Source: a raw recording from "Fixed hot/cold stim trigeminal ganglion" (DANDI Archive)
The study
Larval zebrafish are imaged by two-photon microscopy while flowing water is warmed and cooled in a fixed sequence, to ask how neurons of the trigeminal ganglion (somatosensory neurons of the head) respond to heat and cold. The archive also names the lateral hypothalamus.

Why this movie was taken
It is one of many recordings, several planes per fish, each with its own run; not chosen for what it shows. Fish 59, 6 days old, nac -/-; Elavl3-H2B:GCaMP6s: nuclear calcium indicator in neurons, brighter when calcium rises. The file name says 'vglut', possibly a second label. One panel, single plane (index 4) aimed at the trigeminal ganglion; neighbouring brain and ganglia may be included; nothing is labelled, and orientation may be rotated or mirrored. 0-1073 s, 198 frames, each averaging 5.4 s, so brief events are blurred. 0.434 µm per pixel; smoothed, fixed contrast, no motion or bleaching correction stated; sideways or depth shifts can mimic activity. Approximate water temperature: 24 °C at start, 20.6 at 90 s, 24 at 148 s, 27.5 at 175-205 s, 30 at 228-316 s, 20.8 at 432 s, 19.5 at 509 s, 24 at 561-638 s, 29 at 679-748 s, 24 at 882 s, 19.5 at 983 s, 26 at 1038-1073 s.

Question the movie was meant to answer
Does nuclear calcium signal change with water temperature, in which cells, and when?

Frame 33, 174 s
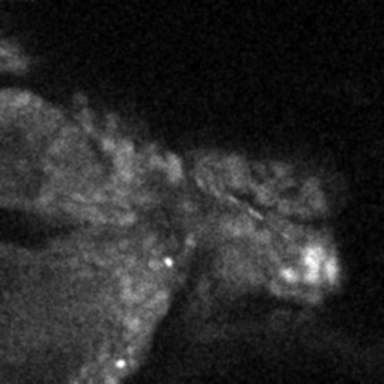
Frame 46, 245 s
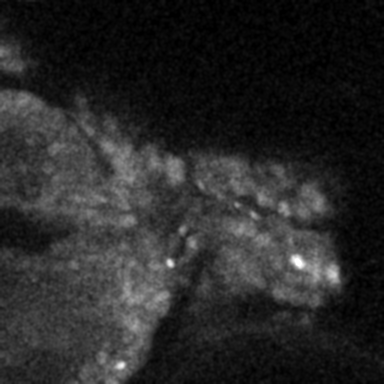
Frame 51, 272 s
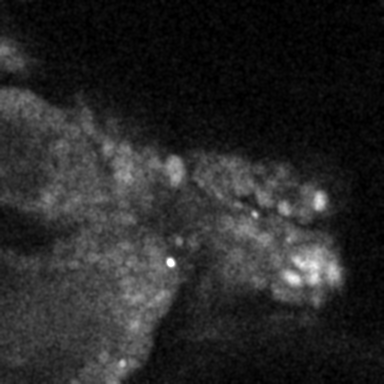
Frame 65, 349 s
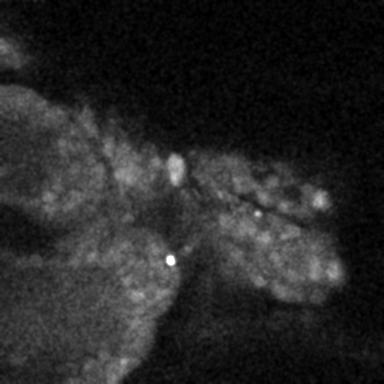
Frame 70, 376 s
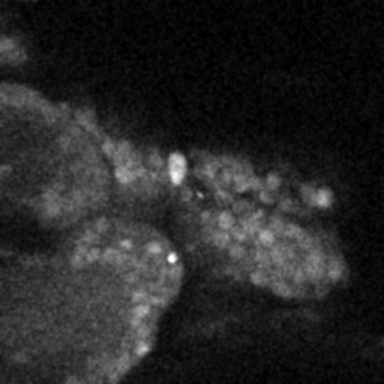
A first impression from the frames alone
Heat-responsive ganglion neurons burst together and on and off while the water is steadily warm. Several adjacent nuclei rise and fall together at 169-185, 218-240, 272, 300, 316, 654 and 686-714 s, while most of the ganglion stays dim. Several of these bursts fall within temperature holds. Gaps between burst peaks are about 16-38 s, so they recur but are not clearly rhythmic. Established view: somatosensory neurons in a ganglion are not thought to excite one another synaptically, and a simple thermoreceptor would fire tonically or adapt once. Synchrony under a constant stimulus therefore needs a shared cause. Inferred options: overlapping skin territory with local temperature fluctuations; heat-evoked struggles or jaw movements exciting them mechanically; electrical or glial coupling between neighbouring cell bodies; or channel desensitisation reset by a common event. The 5.4 s frames cannot show whether one cell leads.

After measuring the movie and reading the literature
Warmth makes a ganglion cell cluster burst together
In one larval zebrafish a compact patch of sensory-ganglion neurons lights up together in brief, irregular bursts, almost only in warm water (47 of 51 bursts over four recordings), so something besides the slowly changing water temperature must set the moment of each burst; what that is was not tested.

A compact group of nuclei at the outer end of the lower ganglion lobe bursts in unison. In 8 of 10 events all five measured nuclei rise together. The clearest evidence is a nucleus separated from the clump: it follows at r = 0.78 here and 0.77-0.92 in the three other planes of this fish, against shift-null maxima of 0.26-0.32 and control points of 0.04-0.18. Pooled over four planes, 47 of 51 peaks lie at or above 25 C; four, in planes 2 and 3, do not. Half of the main movie's peaks fall on near-flat bath temperature.

Could the data handling make this? Averaging 13 raw frames over 5.4 s hides order within a burst and brief movement, so "synchronous" means within about 5 s. Smoothing blends touching nuclei but not the separate one. Focus drifts with temperature by about one plane: cold plane 4 looks like warm plane 5, cold 3 like warm 4, cold 2 like warm 3. Since the cluster is visible in each of those warm planes, its cold silence is not mere loss from view; plane 5 lacks this check. At 169-185 s and 240 s movement or defocus is present; at the other bursts none is detectable. Contrast scaling saturates little of the cluster.

By animal the result is narrow: one fish clearly, fish 47 weakly, fish 60 not. Warmth sets the probability of a burst, not its moment, since near-identical runs share only some burst times.

The first reader treated all neighbours as one group. One nucleus among them stays silent at two of the largest bursts and then glows for about 45 s at 30 C, so position alone does not decide membership. Weak spots near the brain, about 90-105 µm away, brighten with bursts; three of six cross-plane tests support this at the test's floor, two are borderline and one fails.

Seen: synchrony, warm-gating, irregular timing. Untested: the cause. That a shared trigger is needed follows by inference; reafference from brief heat-provoked movement is my best guess (about 45%), although 13 of 15 motion measures show no difference at bursts and no behaviour or paralysis is recorded. Local warm eddies and warmth-dependent coupling or efferent drive (about 22% each) stay open.

The nearest opened paper reports strong unexplained spontaneous trigeminal transients in paralysed larval zebrafish (PMC10423815); clustered firing is known in injured mouse ganglia (PMC12140901). What remains new is warm-gated synchrony of a compact cluster, in one fish. Fast imaging with tail and jaw cameras, then paralysis, would decide.

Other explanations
1. Shared skin field with local warm pulses in the flow (about 22%). FOR: warm-gated, irregular, common to neighbours. AGAINST: dF/F 1-2 on near-flat bath temperature; nuclei U and A, active in warmth, do not follow the bursts. Local eddies were not measured.
2. Warm-excitable cells synchronised by electrical, glial, efferent or vascular influence (about 22%). FOR: compact cluster, little detectable motion; clustered firing exists in injured mouse ganglia (PMC12140901). AGAINST: A is not recruited at 180 and 316 s, though it could be an uncoupled type. No coupling test is possible here.
3. Focus shift as main cause (about 3%). AGAINST: four planes, isolated single frames, little else changes, cold silence survives focus matching. May contribute at 169-185 and 240 s.
4. Scatter from one cell (about 3%). AGAINST: separate nucleus 12-22 µm away follows at r 0.77-0.92 while control points give 0.04-0.18; ratios change.
5. Independent thermoreceptors that simply track slow bath temperature, without a shared trigger: rejected by synchrony on flat temperature. The remaining 5% is unassigned.

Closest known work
Nearest: PMC10423815 (opened passages): GCaMP6s in head ganglia of paralysed larval zebrafish; "strong spontaneous calcium transients" in many trigeminal recordings, function unclear. Same: irregular trigeminal transients in this animal. Differs: no temperature, no clustered synchrony in the passages read. Left as new: warm-gating and synchrony within a compact cluster, in one fish.
PMC12140901 (opened passages): adjacent mouse dorsal root ganglion neurons fire together after nerve injury, triggered by vessel movement via Piezo2; vessel poking evoked none in 8 normal ganglia. Same: clustered firing. Differs: injured mammal, not heat-gated.
PMC5653240 (opened passages): Drosophila class IV neurons burst and pause under noxious heat. Differs: cell-intrinsic, synchrony not treated in the passages read.
PMC12222022 (opened passages): cheek-innervating mouse trigeminal neurons mostly quiescent at 30 C; unstimulated activity after PGE2.
PMC6625980 (opened passages): dorsal root ganglion activity higher in awake mice.
PMC8530527 (opened passages): corollary discharge reshapes lateral-line reafference.
PMC12633415 (opened passages): zebrafish trpa1b trigeminal neurons, chemical agonists.
None of the last four shows heat-gated cluster bursts in the passages read.

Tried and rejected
Motion or focus as sole cause. Single-source scatter. Stimulus-time locking. Saturated bright brain dot as motion gauge: z-scores unusable. Whole-field search for co-active pixels against a global shift null: main movie 0.55 against a 95% level of 0.49, plane 5 0.65 against 0.60, plane 3 0.51 against 0.58 (not significant); in plane 2 the top point (0.57 against 0.56) is in the upper ganglion. Automatic peak picking merged touching nuclei, so nuclei were hand-placed. Lobe identity (trigeminal versus facial/lateral line) could not be assigned. An earlier draft gave the far spots as 85 µm; recomputed as about 90-105 µm.

